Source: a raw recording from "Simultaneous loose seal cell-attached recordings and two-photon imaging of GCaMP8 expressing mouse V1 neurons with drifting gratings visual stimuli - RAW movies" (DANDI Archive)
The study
Layer 2/3 neurons of mouse primary visual cortex express jGCaMP8 calcium sensors from an AAV (synapsin promoter). Two-photon imaging is combined with loose-seal recording of one neuron's action potentials to ask how quickly and reliably fluorescence reports them.

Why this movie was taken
It is one of many such recordings, not chosen for its content. Lightly anaesthetized male mouse 478411, about 101 µm deep; cell bodies and neuropil express jGCaMP8f (brighter as calcium rises). Top panel: fluorescence. Bottom: dF/F of the same field against each pixel's 25th percentile, -9.3% (black) to +54.6% (white). The recorded putative pyramidal neuron is about 32% from the left and 62% from the top of each panel. Full-field gratings (1 Hz drift): 180° 1.8-3.8 s, 315° 5.8-7.8, 225° 9.8-11.8, 225° 13.8-15.8, 135° 17.8-19.8, 270° 21.8-23.8, 45° 25.8-27.8, 270° 29.8-31.8. Pipette-recorded spikes: 1.0, 2.0, 3.2, 18.6 (two), 22.3 s. Pixel 0.42 µm; 201 frames over 32.79 s, each averaging 20 raw frames (122 Hz), about 0.16 s, so fast kinetics are blurred. Smoothed; no motion or bleaching correction; may be rotated or mirrored.

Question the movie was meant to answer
Does fluorescence in the recorded neuron, other cells or neuropil change with action potentials or gratings, and if so, when and where?

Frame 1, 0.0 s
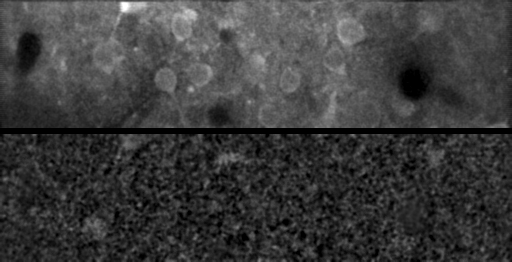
This is a thin optical slice through layer 2/3 of visual cortex, where neurons receive visual and local input through a dense felt of dendrites and axons, the neuropil. When a neuron spikes, voltage-gated calcium channels open, and jGCaMP8f binds the entering calcium and brightens; pumps and buffers then clear it, typically within a fraction of a second. In neuropil, the signal pools many unresolved processes. The cell bodies appear as rings because the sensor fills the cytoplasm but is largely kept out of the nucleus. The dark round or oval gaps (one large, one oval, two small) are probably blood vessels, which lack sensor. The recorded neuron is one ring, with a thin process leaving it, probably a dendrite; the dark oblique stripe ending at this soma is probably the pipette or its shadow. Drifting gratings will test which cells and neuropil respond, while the pipette gives the recorded cell's true spike times.

Before this clip's first grating or recorded spike, the network is mostly quiet: the dF/F is grainy noise, and the recorded soma does not stand out. A weak elongated patch beside a small vessel (about 12%), and a soma-sized one between the oval vessel and the pipette (about 11%), are probably spontaneous local activity or the tail of earlier activity.

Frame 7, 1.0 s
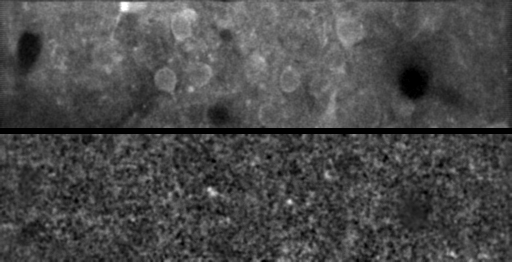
The local network moves from quiet to a brief, diffuse rise at 1.0 s, just as the recorded neuron fires its first spike. Until 0.8 s neuropil stays near baseline (under 3%) and the early patches fade, as brief local activity would. Then neuropil calcium lifts to about 7% across much of the tissue while the large sensor-free vessel stays dark. With no grating on, this is probably spontaneous synchronized input, which is common in lightly anaesthetized cortex and could help trigger the spike.

Several somatic rings look fainter at this moment mainly because the neuropil around them brightens more than they do; the tissue itself does not shift measurably. The sharpest spots sit at cell edges or in neuropil, and are probably small active processes or boutons. The recorded soma brightens by about 5%, no more than the neuropil around it. Its single spike falls at the start of this averaged frame or later, so its calcium may still be building.

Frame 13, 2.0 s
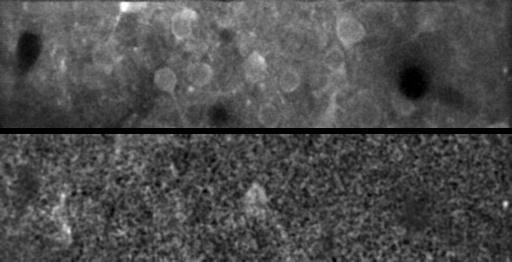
The recorded neuron's first spike is probably followed by a small somatic calcium transient. At 1.1 s its soma brightens by about 9%, some 5% more than the surrounding signal would predict, and it is back near baseline by 1.3 s, a pace that suits one spike and a fast sensor. A soma between the oval vessel and the pipette flashes at the same moment (about 25%), as the diffuse neuropil rise ends.

Neuropil stays low until 1.6 s, then lifts to about 8% as the 180° grating begins. An unrecorded mid-field soma brightens with it, from 13% at 1.8 s to 22% at 2.0 s, across most of its body, and a thin process near the oval vessel, probably a dendrite, lights along its length. Filling a soma fits spike-driven calcium entry. One onset cannot separate a visual response from spontaneous firing.

The recorded soma is already raised again at 2.0 s (about 11%, more than its surroundings predict), in the frame that holds its second spike.

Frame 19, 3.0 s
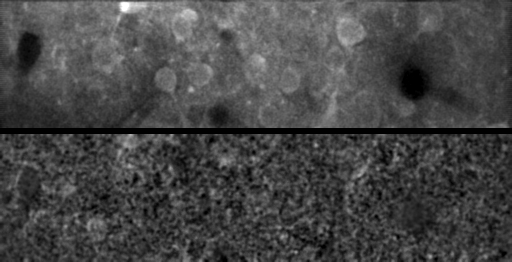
The recorded neuron's second spike probably leaves a calcium trace: its soma stays raised at 2.1 s (about 11%, again more than its surroundings predict) and has halved by 2.3 s.

The 180° grating also lifts neuropil to about 13% at 2.1 s, and it stays at 5–10% through 3.0 s, so input continues but weakens. The mid-field soma peaks at 24% at 2.1 s, drops to 9% by 2.3 s and returns to 16% at 2.6 s, suggesting a second, smaller bout of firing rather than steady drive. The process near the oval vessel is brightest at 2.1 s and lost by 2.3 s, the pace expected of calcium clearance after a short burst.

From 2.5 to 2.8 s a thin process lights up above and along one flank of the recorded soma, sharpest and beaded at 2.6 s, then fades by 3.0 s. The pipette records no spike then, so it is probably another cell's dendrite or axon. At 3.0 s the soma between the oval vessel and the pipette glows again faintly (about 17%), as it did at 1.1 s, and a thin line follows the flank of the bright neuron beside the large vessel, perhaps an active process.

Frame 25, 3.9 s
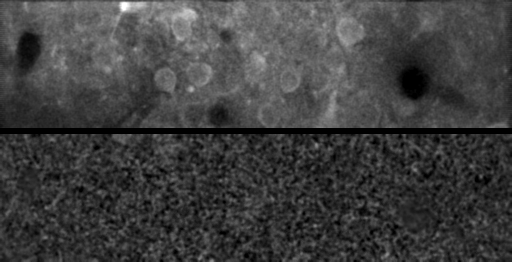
The mid-field neuron that responded at grating onset fires what is probably another brief burst late in the 180° grating. At 3.3 s its soma stands out strongly in dF/F (about 25%), with thin processes lit below it on both sides, as expected if spikes invade the proximal dendrites. Calcium clears quickly: only about 5% remains at 3.4 s and almost none by 3.8 s. This follows its 2.1 s peak by about 1.2 s, close to one drift cycle, but one trial cannot show phase-locking or tuning.

The recorded neuron spikes at 3.2 s, and its soma probably reports it: it holds at 8%, 7% and 1% from 3.1 to 3.4 s while the neuropil around it falls from 8% to 4% to −4%. The excess of about 4% is near the limit of detection.

Neuropil is at 7% at 3.1 s, when a tiny spot also flashes for one frame, possibly a bouton or spine. It then collapses below baseline by 3.4 s with the grating still on, so broad drive does not last the whole stimulus. Just after offset, at 3.9 s, it recovers only slightly.

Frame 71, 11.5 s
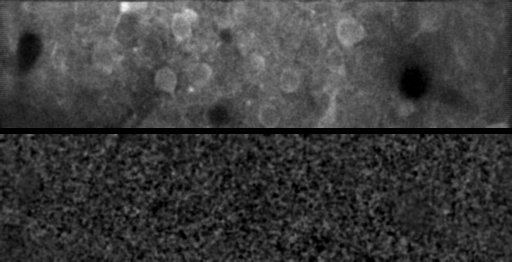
Two gratings in turn drive broad calcium rises in neuropil. After a brief lift at 4.1 s (6%, 0.3 s after the previous offset) and quiet until 5.9 s, the 315° grating brings a rise within about 0.3 s that peaks near 15% at 6.7 s and continues, weaker, to about 7.9 s, just past offset. The small neuron against the large vessel (24%) and the patch beside a small vessel (37%) brighten with it. Vessel lumens stay dark, fitting many axons and dendrites active together.

The tissue is near silent from 8.2 to 9.8 s. About 0.2 s into the 225° grating a short bent process above the recorded neuron, probably a dendrite, lights up and the bright neuron beside the large vessel rises modestly (14%). Neuropil reaches 13% at 10.2 s, is still 9% at 11.0 s, then collapses by 11.1–11.3 s with about half a second of grating left. This response is shorter than the 315° one, which could reflect direction, adaptation or inhibition.

The beaded process along the recorded soma's flank lights again at 11.0 s, where one did at 2.6 s. The recorded soma stays dimmer than its surroundings and the pipette records no spikes, so this is probably another cell's process.

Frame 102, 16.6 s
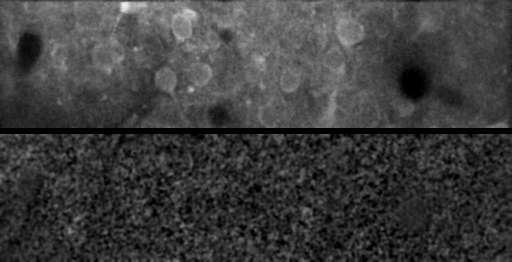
The second 225° grating brings another broad, transient rise in calcium, which strengthens the case that this stimulus drives input here. Neuropil first lifts briefly at 12.1 s (7%), about 0.3 s after the previous grating ends, possibly an off response or spontaneous input, and is silent by 13.1 s. It then reaches 12% at 14.1 s (0.3 s after onset), peaks near 16% at 14.3 s, holds at 11% to 15.1 s and collapses to 3% by 15.2 s, about half a second before offset. The first 225° trial also collapsed early, which would fit adaptation or inhibition curbing the input. In other work, neuropil responses in this layer are more reliable from trial to trial than those of neighbouring cells, especially under light anaesthesia [PMC5519560].

The beaded process along the recorded soma's flank is lit at both 14.1 and 14.9 s, as at 2.6 and 11.0 s, while that soma stays dimmer than its surroundings and the pipette records no spikes, so it is probably a recurrently active process of another cell. An oblique process beyond the large vessel also lights, as at 10.3 s, and a soma beside the oval vessel glows at about 30–35% from 14.3 to 15.1 s; both briefly outlast the neuropil at 15.2 s. By 16.6 s the tissue is quiet.

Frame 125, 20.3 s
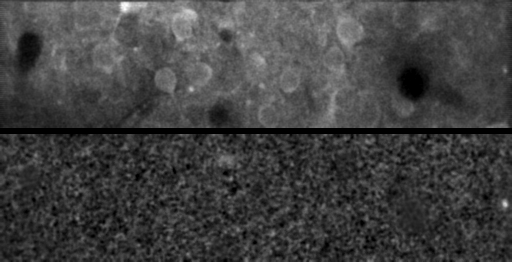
The 135° grating evokes an input volley as strong as most others but much shorter. Neuropil flickers up to about 6% at 17.0 s without a grating, then jumps to 15% at 18.0 s, about 0.2 s after onset, and is back to 4% by 18.4 s. A soma beside the oval vessel flashes at 18.2 s (about 41%), the same one that glowed at 14.9 s. Two weaker neuropil lifts follow at 18.9 s (9%) and 19.5 s (8%), which could be spontaneous or grating-driven.

The recorded neuron's pair of spikes at 18.6 s is probably visible: its soma rises from under 1% at 18.5 s to 8% at 18.7 s and 11% at 18.9 s, about 5% more than its surroundings predict, and is nearly back by 19.2 s. Neuropil lifts at the same time, so this neuron seems to spike with shared input.

At 19.7 s a thin process near the recorded cell's neighbour lights up and the small neuron against the large vessel brightens (16%). A compact spot at the tissue's far edge, possibly a bouton or spine, is bright at 19.0 and 20.3 s but not 19.7 s. A weak patch beside a small vessel at 20.3 s may be local activity.

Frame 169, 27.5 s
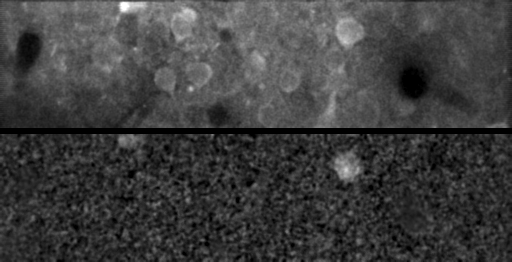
The first 270° grating drives a strong, lasting network response. After a small lift near 21.1 s, neuropil rises within 0.3 s of onset, peaks at 19% at 22.5 s and stays above 11% to offset, clearing by 24.4 s. At 22.3–22.5 s a branching dendrite entering from beyond the field lights up, and another process from the same side runs into the patch beside the small vessel, which flares to 67%. Two somata, beside the oval vessel and between it and the pipette, brighten too. The recorded neuron spikes at 22.3 s, but its soma (12%) stays dimmer than the neuropil around it (22%), so any spike signal is uncertain.

The recorded cell's neighbour starts to flare at 23.9 s, just after offset, and peaks at 24.3 s (42%) with a process lit below, probably a dendrite.

After quiet at 25.6 s, the 45° grating lifts neuropil and the bright neuron beside the large vessel. That soma peaks at 26.4 s (59%), dips, and peaks again at 27.1 s (54%), at least two bursts about 0.65 s apart. Its rim leads and its centre fades last, probably because nuclear calcium lags; somatic calcium can enter the nucleus in hippocampal neurons [PMC1950097]. Neuropil drops by 27.5 s, before offset.

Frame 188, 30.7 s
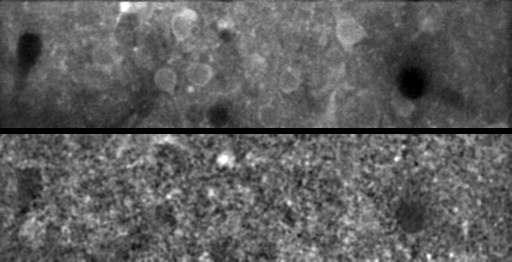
The network falls quiet after the 45° grating, then repeats its 270° response. At 28.0 s, 0.2 s after the 45° offset, the small neuron against the large vessel flares (39%), probably in a brief burst as it may have done at 19.7 s, and its calcium has cleared by 28.2 s. The bright neuron beside that vessel decays to a trace by 28.5 s, and the field is near silent until 29.8 s.

The second 270° grating lifts neuropil to 10% by 30.0 s and 17% by 30.3 s. At 30.3 s three somata flare together: the bright neuron (39%), the one beside the oval vessel (47%) and the one between it and the pipette (57%, with a dark nucleus). The dendrite and process that lit in the first 270° trial light again, with the patch beside the small vessel (47%). This repeat, after the same direction, points to visual drive rather than coincidence. By 30.7 s neuropil is still at 16% and the patch still bright, but the somata have faded, so their bursts are brief within a longer shared input.

The recorded soma (6%) stays dimmer than the neuropil around it (19%) at 30.7 s, and the pipette records no spikes, so the surrounding activity is not matched by firing in this cell.

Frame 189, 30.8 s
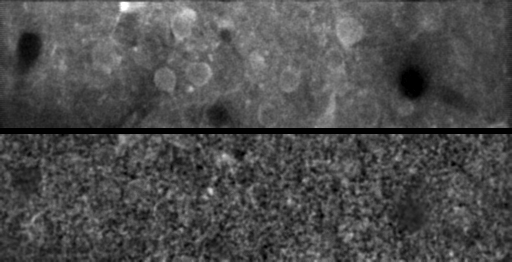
The broad calcium rise halves within one averaged frame, 1.0 s into the second 270° grating, with 1 s of stimulus still to come. Neuropil drops from about 16% to 8% across the field while the large vessel's lumen changes little, so the fall is in sensor-containing tissue, as expected if shared input weakens and processes clear their calcium quickly. The patch beside the small vessel falls with it, from 44% to 22%. As in both 225° trials, activity does not last as long as the stimulus, which fits inhibition or adaptation, or a fluctuating brain state; the first 270° trial, in contrast, lasted to offset. Somatic rings look crisper because the neuropil around them dims.

Some local signals outlast the drop: a fine, forked process near the oval vessel stands out, probably a dendrite or axon, and a compact spot persists beside the recorded cell's neighbour. The recorded soma shows no rise of its own (about 5%, below the neuropil around it), and the pipette records no spikes.

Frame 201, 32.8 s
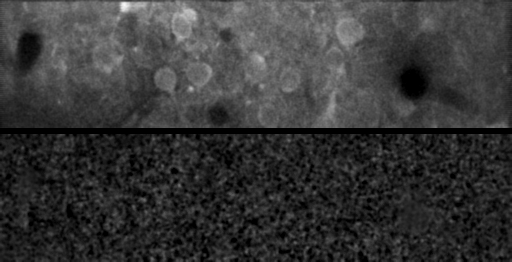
The recorded cell's neighbour probably fires a brief burst as the network returns to quiet. At 31.0 s, 1.2 s into the second 270° grating, calcium rises across its whole soma (about 21%) while the recorded soma and other neurons do not rise with it. It is still 18% at 31.2 s and near 6% by 31.5 s, matching its fast clearance earlier. This neuron also flared around the first 270° trial, but starting at offset, so the timing does not repeat; neither burst had a counterpart in other directions, yet tuning is unproven with two trials.

Neuropil finishes falling in steps, from 8% at 31.0 s to baseline by 31.3 s, still 0.5 s before offset. It lifts by only 1–2% at 31.8 s as the grating ends, then is silent through 32.8 s. A compact spot in neuropil near the bright neuron beside the large vessel flashes at 31.8 and 32.5 s but not between, perhaps a bouton or spine active twice.

The recorded soma ends quiet, as its pipette does. Across the movie, broad neuropil rises and neighbours' bursts are far larger than the small rises, about 4–6% above surroundings, that accompany most of its sparse spikes.

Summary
Layer 2/3 neurons here sit in a felt of axons and dendrites. Spikes and synaptic input let calcium in, jGCaMP8f brightens, and clearance dims it within a few averaged frames. Neuropil calcium rises across the field after all eight grating onsets, within about 0.2–0.4 s, to peaks of 13–19%, while vessel lumens stay dark; between gratings it averages about 1%, with brief lifts to 5–7% (as at 1.0, 12.1 and 17.0 s). The response is strongest and longest in the first 270° trial and shortest at 135° (about 0.4 s). The tissue moves sideways by less than 0.2 µm and vessel edges stay equally sharp, so these rises are mostly calcium; somatic rings fade during them because the surrounding neuropil brightens more. Individual neurons probably burst on their own schedules: a mid-field soma at 2.1 and 3.3 s, the recorded cell's neighbour at 24.3 and 31.0 s, the bright neuron beside the large vessel at 26.4, 27.1 and 30.3 s, and a small one against that vessel at 28.0 s. In both 270° trials the same branching dendrite lights up. The recorded neuron fires rarely, and most of its spikes come with a small somatic rise. The tissue ends quiet at 32.8 s.

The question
Yes for neuropil, probably for the recorded neuron, and partly for other cells. Neuropil follows every grating onset, though the response often ends early. In other work, neuropil in this layer responds to gratings more reliably than single cells, especially under light anaesthesia [PMC5519560]. In the recorded soma, once the surrounding signal is allowed for, the largest rises of the whole clip follow the spikes at 1.0, 2.0, 3.2 and 18.6 s (two), each about 4–6% and gone within roughly 0.2–0.6 s. The 22.3 s spike, buried in the strongest neuropil rise, is uncertain. Such a rise is not proof of a spike by itself: in a comparison recording without spikes the soma region also brightened once. Missing some single spikes is expected, as it is common with other sensors in population imaging [PMC8060029]. Several other neurons brighten during gratings, but with one or two trials per direction their tuning is unproven, and the neighbour's 24.3 s burst and the 28.0 s burst fall after offset.

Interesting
1. The patch beside the small vessel brightens most in the two 270° trials (67% and 47%), then at 315° (37%), and less in others (about 19–29%). In both 270° trials it lights with a process that runs into it from beyond the field, and with a branching dendrite from the same side. It could be a direction-preferring cell's dendrite or soma partly in the plane. Confidence is moderate: the repeat is persuasive, but there are only two trials. A z-stack and many randomized directions would test this.

2. Broad activity often ends before the grating does (by 11.3, 15.2, 18.4 and 31.3 s), yet the first 270° response lasts to offset and the second does not. Since the same direction gives both, brain state, adaptation or inhibition may set the duration. Confidence is high that durations vary and low on the cause. Many repeats with LFP or pupil recording, then interneuron silencing, would separate these.

3. The bright neuron beside the large vessel peaks twice about 0.65 s apart during 45°, too short for one burst per 1 s drift cycle, and its centre stays bright as its rim fades. It also flares in the second 270° trial but barely in the first. This could mean variable bursting, with slower nuclear calcium if some sensor enters the nucleus. Confidence is low on the burst pattern and moderate on the centre's lag. Repeated trials at several temporal frequencies, and a nucleus-targeted sensor imaged at full rate, would test both.

